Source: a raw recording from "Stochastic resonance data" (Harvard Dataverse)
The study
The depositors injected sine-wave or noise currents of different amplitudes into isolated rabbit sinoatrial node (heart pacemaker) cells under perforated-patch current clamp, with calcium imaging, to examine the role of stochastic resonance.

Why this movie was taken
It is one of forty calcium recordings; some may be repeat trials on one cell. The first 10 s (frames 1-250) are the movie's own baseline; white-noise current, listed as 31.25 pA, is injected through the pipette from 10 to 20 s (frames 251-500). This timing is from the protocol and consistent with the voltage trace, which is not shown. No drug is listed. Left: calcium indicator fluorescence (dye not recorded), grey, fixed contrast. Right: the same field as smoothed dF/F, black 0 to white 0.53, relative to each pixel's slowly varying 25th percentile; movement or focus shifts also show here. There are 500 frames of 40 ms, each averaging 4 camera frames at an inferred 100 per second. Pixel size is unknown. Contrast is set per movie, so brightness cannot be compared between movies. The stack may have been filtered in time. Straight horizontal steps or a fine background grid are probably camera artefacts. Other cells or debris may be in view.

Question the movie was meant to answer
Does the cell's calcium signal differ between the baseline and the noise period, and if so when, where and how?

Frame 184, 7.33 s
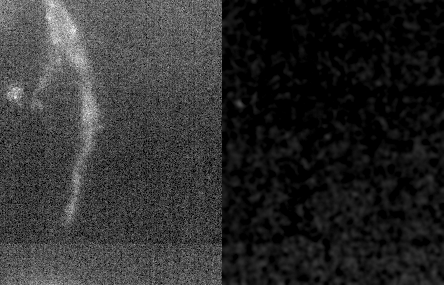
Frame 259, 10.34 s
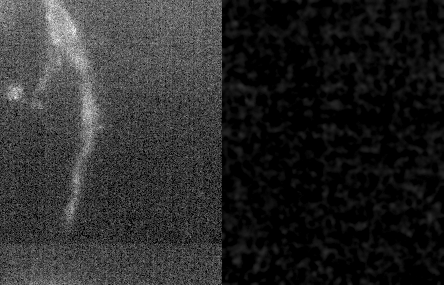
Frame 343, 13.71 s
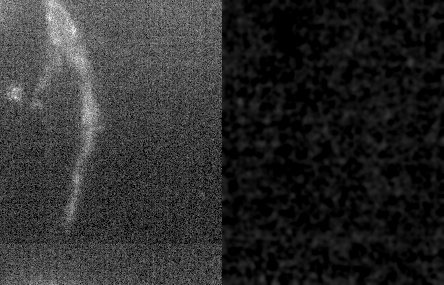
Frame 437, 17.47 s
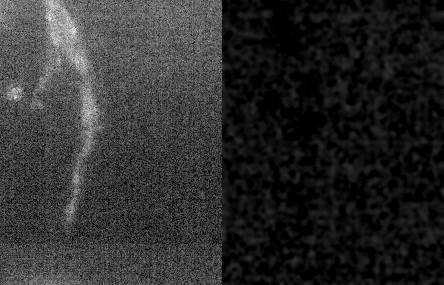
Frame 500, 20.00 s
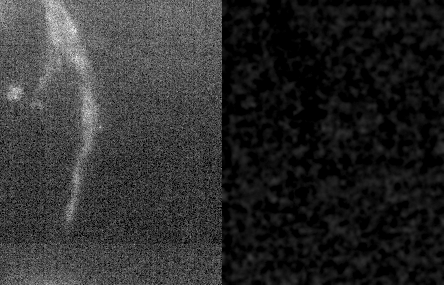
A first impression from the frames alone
Whether a local release crosses into the shaft may depend on recovery time, not on its size. Seen: the 11.30 s release (about 0.15 dF/F, 0.37 s after the last beat) stops at the junction. The 13.75 s release is weaker (about 0.1, some 0.47 s after the last beat) yet moves slowly to mid-shaft. The 17.60 s release (0.15-0.2, about 0.50 s after) enters the upper shaft, with a faint tail further down at 17.68 s. So the weaker release crossed and a stronger one did not; the two crossings had the longer recovery. Established: ryanodine receptor release recovers with time as receptors recover and SERCA refills the store. Inference: the shaft may regain the ability to carry calcium-induced release later than the broad end, making the junction a time-dependent gate. In baseline the action potential usually comes first and hides this. Only three events, so this is a hypothesis.

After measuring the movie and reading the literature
Three calcium releases, no recovery rule shown
In one pacemaker cell, three local calcium releases that had time to run before the next beat spread to slightly different distances, but three events cannot show that recovery time decides this, and the further tests available gave no support for it.

What is missing comes first: the claim needs many uncaptured releases, the voltage trace and faster imaging. This movie has three such releases, no voltage and 40 ms frames, so the relation cannot be tested properly here, and the partial tests did not support it.

Pacemaker cells of the sinoatrial node release calcium from internal stores in small patches before each beat. In this cell they begin mostly in the broad end. During noise, three were left visible by late beats. The reader saw one stop at the junction and a weaker one cross, and proposed that the shaft recovers later, as a time-dependent gate.

All 3 of 3 releases are real. But the 11.3 s release does pass the junction, reaching y 81-87 against y 99-105 for the 17.6 s release, which is not weaker. Only the 13.75 s release is both weaker and further reaching, and it is ambiguous. Junction signal has gone when the shaft peaks (overlap 0.37 against 0.80 for 17.6 s), which suggests two releases. Its reach advances frame by frame, and its delay is only slightly longer than at 17.6 s, which suggests one slow wave. My earlier preference for two releases is withdrawn.

In 22 releases with at least one frame of lead, reach did not rise with recovery (rho -0.11), but 19 were overtaken by the beat within three frames, so this is weak. Two baseline releases only 0.32 and 0.37 s after a beat reached y 87, as the 11.3 s release did. Beat transients give no sign that the shaft recovers later: all intervals, head rho 0.59 and upper shaft 0.27; baseline alone, 0.46 and 0.50. In recording 605, one setting favoured the reader (rho 0.45), but 10 of 10 stricter variants were non-significant; spread followed amplitude in 8 of 10, which thresholding inflates. Recordings 637, 573 and 577 could not test it.

Processing could matter. Averaging four camera frames can make a fast front look simultaneous, and the depositors may have filtered in time. Scaling out the beat changes the 13.75 s upper-shaft value from 0.30 to 0.12 across reasonable settings and sets the gap depth. The releases themselves are in raw pixels and are not produced this way.

Nearest opened paper: PMC3695077, where early releases in rabbit sinoatrial cells are smaller, shorter and weaker than late ones. What is left as new is only the place, in one cell. The source paper's passages read do not cover it; its figures and supplement were unavailable.

Seen: three releases of different reach. Inferred: ordinary variability. Untested: recovery, refilling, voltage.

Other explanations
(1) Recovery-dependent spread with a later-recovering shaft: about 15%. For: 2 of 2 longer-reaching events came after 0.12 s more recovery than the 1 shorter one; general trend in PMC3695077. Against: n = 3. Beat transients give no sign of a later-recovering shaft: over all 37 intervals head rho 0.59, upper shaft 0.27, lower shaft -0.12; within baseline, head 0.46 and upper shaft 0.50, and upper/head ratio -0.10, so baseline alone shows no regional difference either way. The test is indirect, since beats include channel influx and a preceding local release.
(2) Spread set by release size: possible contributor. For: 605, spread against amplitude rho 0.44-0.72, positive in 10 of 10 variants and p<0.05 in 8 of 10, though fixed thresholds inflate such a relation; E1 against E3. Against: E2 is weakest yet its signal extends as far as E3 if it is one wave; in the 22 releases of 597 the relation is not significant (rho 0.34, p 0.12).
(3) Noise current depolarising the membrane and helping E2 and E3: possible; a small step below y 108 at frame 442 (0.09-0.14) fits, but there is no voltage here.
(4) Focus, motion or camera artefact: under 5%; signals are local, last a few frames and appear in the raw panel.

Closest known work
Nearest: PMC3695077 (passages read). Same: rabbit sinoatrial cells, 2D camera, releases timed from the last beat; in 9 cells early releases are smaller, shorter and weaker than late ones, and many late ones propagate until engulfed by the beat; store refilling, L-type channels and calcium-induced release are offered as reasons. Differs: no noise current, and no fixed place along the cell in the passages read. Left as new: only the place, the broad-end-to-shaft region, in one cell. PMC11592670 (passages read): release-unit size and position govern propagation, with refractory units in the model; imaging of receptors plus simulation. PMC13174630 (passages read): source paper. PMC3656860 and PMC13754233: search results only, not opened.

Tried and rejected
Withdrawn from my first version: that E2 is clearly two releases (delay and trough resemble E3), and that releases repeatedly stop in one stretch (17 of 22 last-seen fronts lie at y 75-93, but 19 of the 22 were overtaken by the beat within 3 frames, and the 2 completed stops differ in place). Upper-shaft signal without a head signal: 1 frame (475; 0.14 against 0.05), half a frame before a beat, so weak evidence for a separate site. Head depletion by a prior release: head beat transients after E1-E3 rank 36, 31 and 34 of 37, but follow long cycles, so confounded. Clipping: at most 7% of head and 4% of shaft pixels at peaks. The first run of the front-timing check stopped on an error at beat 11; the reach part was rerun, the beat 11 timing was not.

